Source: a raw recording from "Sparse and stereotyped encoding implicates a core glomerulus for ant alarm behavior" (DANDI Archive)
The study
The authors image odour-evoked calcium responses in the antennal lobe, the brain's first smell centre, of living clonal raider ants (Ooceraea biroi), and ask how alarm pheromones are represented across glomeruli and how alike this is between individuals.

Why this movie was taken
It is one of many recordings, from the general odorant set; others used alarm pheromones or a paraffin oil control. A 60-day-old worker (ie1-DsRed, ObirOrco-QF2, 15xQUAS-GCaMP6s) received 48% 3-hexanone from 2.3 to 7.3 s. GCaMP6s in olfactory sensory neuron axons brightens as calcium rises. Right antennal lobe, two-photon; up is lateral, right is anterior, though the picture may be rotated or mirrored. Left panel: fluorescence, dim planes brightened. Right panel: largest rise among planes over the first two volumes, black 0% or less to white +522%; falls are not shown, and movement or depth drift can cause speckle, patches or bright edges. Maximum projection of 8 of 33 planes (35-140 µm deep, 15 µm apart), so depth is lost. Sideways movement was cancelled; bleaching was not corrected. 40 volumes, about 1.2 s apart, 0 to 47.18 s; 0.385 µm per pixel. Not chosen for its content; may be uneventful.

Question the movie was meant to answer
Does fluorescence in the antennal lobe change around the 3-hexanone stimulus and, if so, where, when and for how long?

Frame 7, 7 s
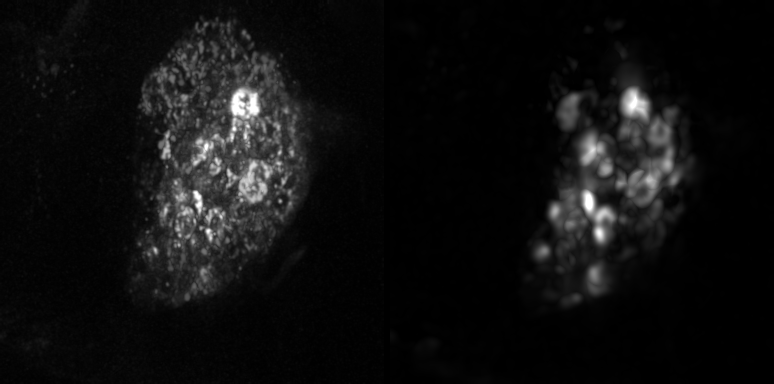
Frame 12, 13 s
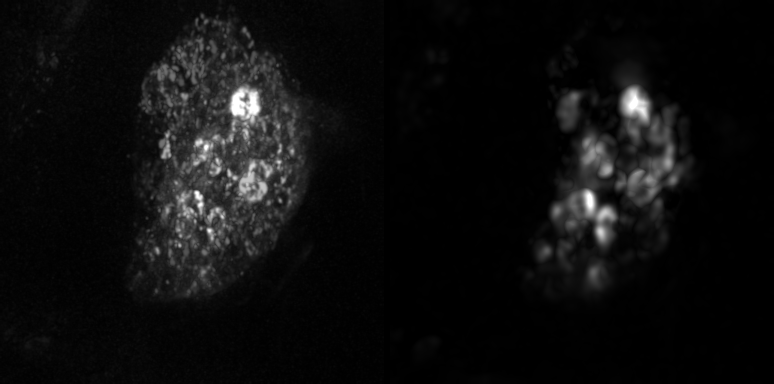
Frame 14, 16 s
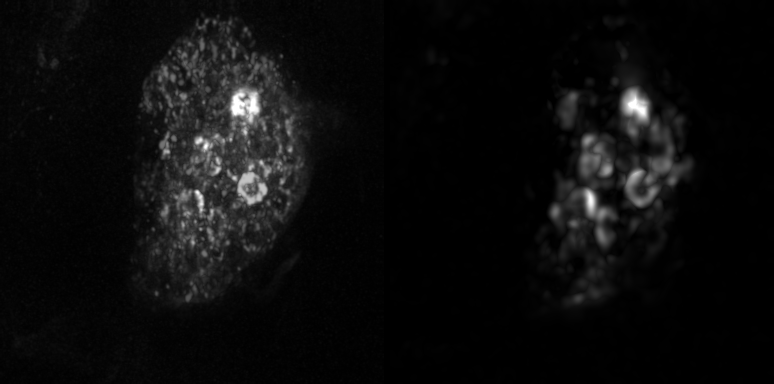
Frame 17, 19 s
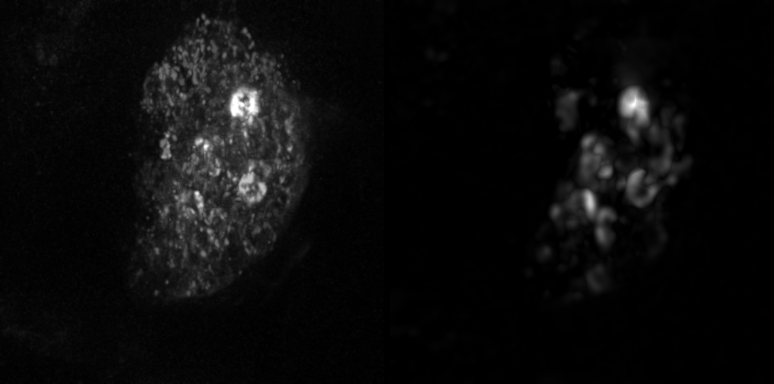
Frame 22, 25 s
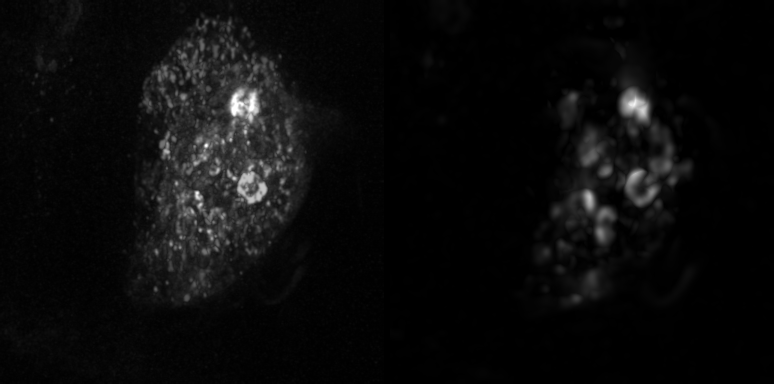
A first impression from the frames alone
Receptor input outlasts a 5 s odour pulse by up to about 40 s, with glomerulus-specific persistence. Seen: the active set stays on a plateau past the end of delivery at 7.3 s. Many medial and anterior-strip units are weak by about 19-25 s, while the leader and the shell remain raised at 44 s and, less certainly, at 47 s. Known: a brief calcium event reported by GCaMP6s normally decays within seconds, so dye kinetics alone are a poor explanation. Inference: lingering ketone at high-affinity receptors, prolonged receptor firing, slow terminal calcium clearance or differing presynaptic inhibition. Lingering odour plus differing affinity could turn concentration into response duration, with the longest-lasting glomeruli being the most sensitive. Movement and uncorrected bleaching weaken the late traces.

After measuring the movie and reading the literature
One or two glomeruli outlast the odour
After a 5-second puff of a strong ketone, most responding smell-centre units in the ant brain fade to half within about 7-20 seconds, but in 3 of 4 recordings (2 of 3 ants) one or two units keep about half or more of their signal some 30-35 seconds later.

What decides the cause could not be tested: no odour measurement, concentration series, purge, trial order, paraffin trial or single-plane data were available. What follows establishes persistence only.

In this ant, 3-hexanone recruits many glomeruli whose receptor axons do not switch off together. Most matched units halve 7-11 s after offset, a medial unit at 23 s and the lateral-anterior leader at about 33 s; the shell keeps about half its peak at 37-42 s. The leader is clipped and the last three volumes follow a depth jump, so the first reader's 44-47 s claim is weak as a number.

The best evidence is a second trial in the same ant. The tissue is steadier, the shell is unclipped and it never halves; on four late frames with the lateral field matched to baseline, its raw brightness is about 2.5 times baseline. Both panels agree (retained 0.87 and 0.97).

Across four 3-hexanone movies, 3 of 39 unit records keep more than half at 37.5-42 s, in two movies (same-ant repeat, ant B); the main leader is borderline at 0.49; ant C has none of 10. Only 2 of 39 never halve, and 30 of 39 halve within 20 s. So the effect belongs to one or two glomeruli in 2 of 3 ants, and was not shown to be the same glomerulus between ants. Persistence ranks similarly in the two trials (rho 0.69) only because of leader and shell (0.45 without them).

Could the projection make it? Taking the largest rise among planes and hiding falls lifts late values, but the floor is about 2-9%, far below the shell. Bleaching acts the other way. In ethanol, 26 of 26 peaks halve within 20 s, although one weak peak in the shell returns late.

Lingering odour read out by differing sensitivity is the simplest account, supported by weak amplitude-duration correlations and weakened by ant C and by a bulk decay no slower than ethanol's. Intrinsic prolonged firing or slow calcium removal remains open. In the ethanol movie leader and shell start bright and fade more than any of 298 random discs, which may be a carried-over tail or ethanol suppression.

Prolonged receptor-axon responses differing by glomerulus are known in flies (PMC5960692), and slow returns in ant projection neurons (PMC2841603). The same laboratory's later paper plots 3-hexanone traces at this age and dose (PMC11265976). The source paper could not be opened. This is a new case of a known kind: the persistence is real, the cause unresolved.

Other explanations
1. Intrinsic prolonged firing or slow terminal calcium removal in particular receptor classes: about 30%; untested. For: nearly flat shell in the repeat beside neighbours halving in 11-18 s. Against: nearly flat in only 1 of the 2 trials in this ant by right-panel dF/F (0.51 in main); 2 of 39 unit records never halve. In the ethanol movie leader and shell start bright and fall to 0.66 and 0.69, below all 298 random discs (minimum 0.71), as a carried-over tail would; but order is unknown, the fall begins after about frame 18, ethanol suppression fits, and carried-over odour would look the same.
2. Presynaptic inhibition differing between glomeruli: about 7%; no test possible.
3. Depth drift, projection or display as main cause: about 5%. The right panel takes the largest rise among 8 planes and hides falls, which biases late values upward; the measured floor is only about 2-9% late, and the left panel, matched-depth frames and fast neighbours agree with persistence. It does corrupt 45-47 s of main, and may explain the main shell's dip.
4. GCaMP6s kinetics plus saturation alone: about 3%. Neighbours decay faster with the same dye; saturation was not measured.

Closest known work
Nearest opened: PMC5960692. Drosophila receptor-neuron axons show on, off and prolonged responses that differ by glomerulus and odour (prolonged median 27%); most positive responses reached baseline within a 20 s record. Left as new here: an ant, and a tail of over 35 s in 2 of 39 unit records, at a far higher dose and without odour measurement.

PMC11265976 (opened): same species, line, age, odour and dose; amplitude/AUC and age; duration not discussed in passages read.

PMC6581506 (opened): fly receptor-axon calcium is sustained during long odour; a decay outlasting the stimulus is mentioned for projection neurons.

PMC2841603 (opened): Camponotus projection neurons, 1 s odour; return over several seconds, occasional prolonged tonic component. Different cell type and dye.

From memory, not opened: 'supersustained' Drosophila responses and ultra-prolonged mosquito CO2-neuron activation (30 did not return them); they would reduce novelty further.

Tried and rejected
- Main frames 38-40: rejected, depth jump.
- 'Still raised at 44-47 s in the leader' as a number: weakened by clipping and the jump.
- A general 'latching' claim: rejected; 2 of 39 unit records.
- Amplitude fully setting duration: rho only 0.41-0.57.
- Between-trial rank as a lobe-wide property: not significant without leader and shell.
- Slow bulk decay as a sign of lingering 3-hexanone: dropped; its median half-decay (9.6 s) equals that of the ethanol movie.
- Ethanol decline as proof of carry-over: not accepted; order unknown, display gains differ, decline begins late.
- Ethanol as a perfectly clean negative: not quite; one weak peak in the shell returns late, and part of its rise coincides with a focus change.
- Ethylpyrazine: unusable.
- Fast ant C units on a movement frame (19.5 px shift at frame 9): speed not trusted; a check used a 5-frame median there.
- Left-panel retention in ant C: noisy and implausible (values from -1.2 to 3.6), not used.
- Two last searches failed for lack of quota.

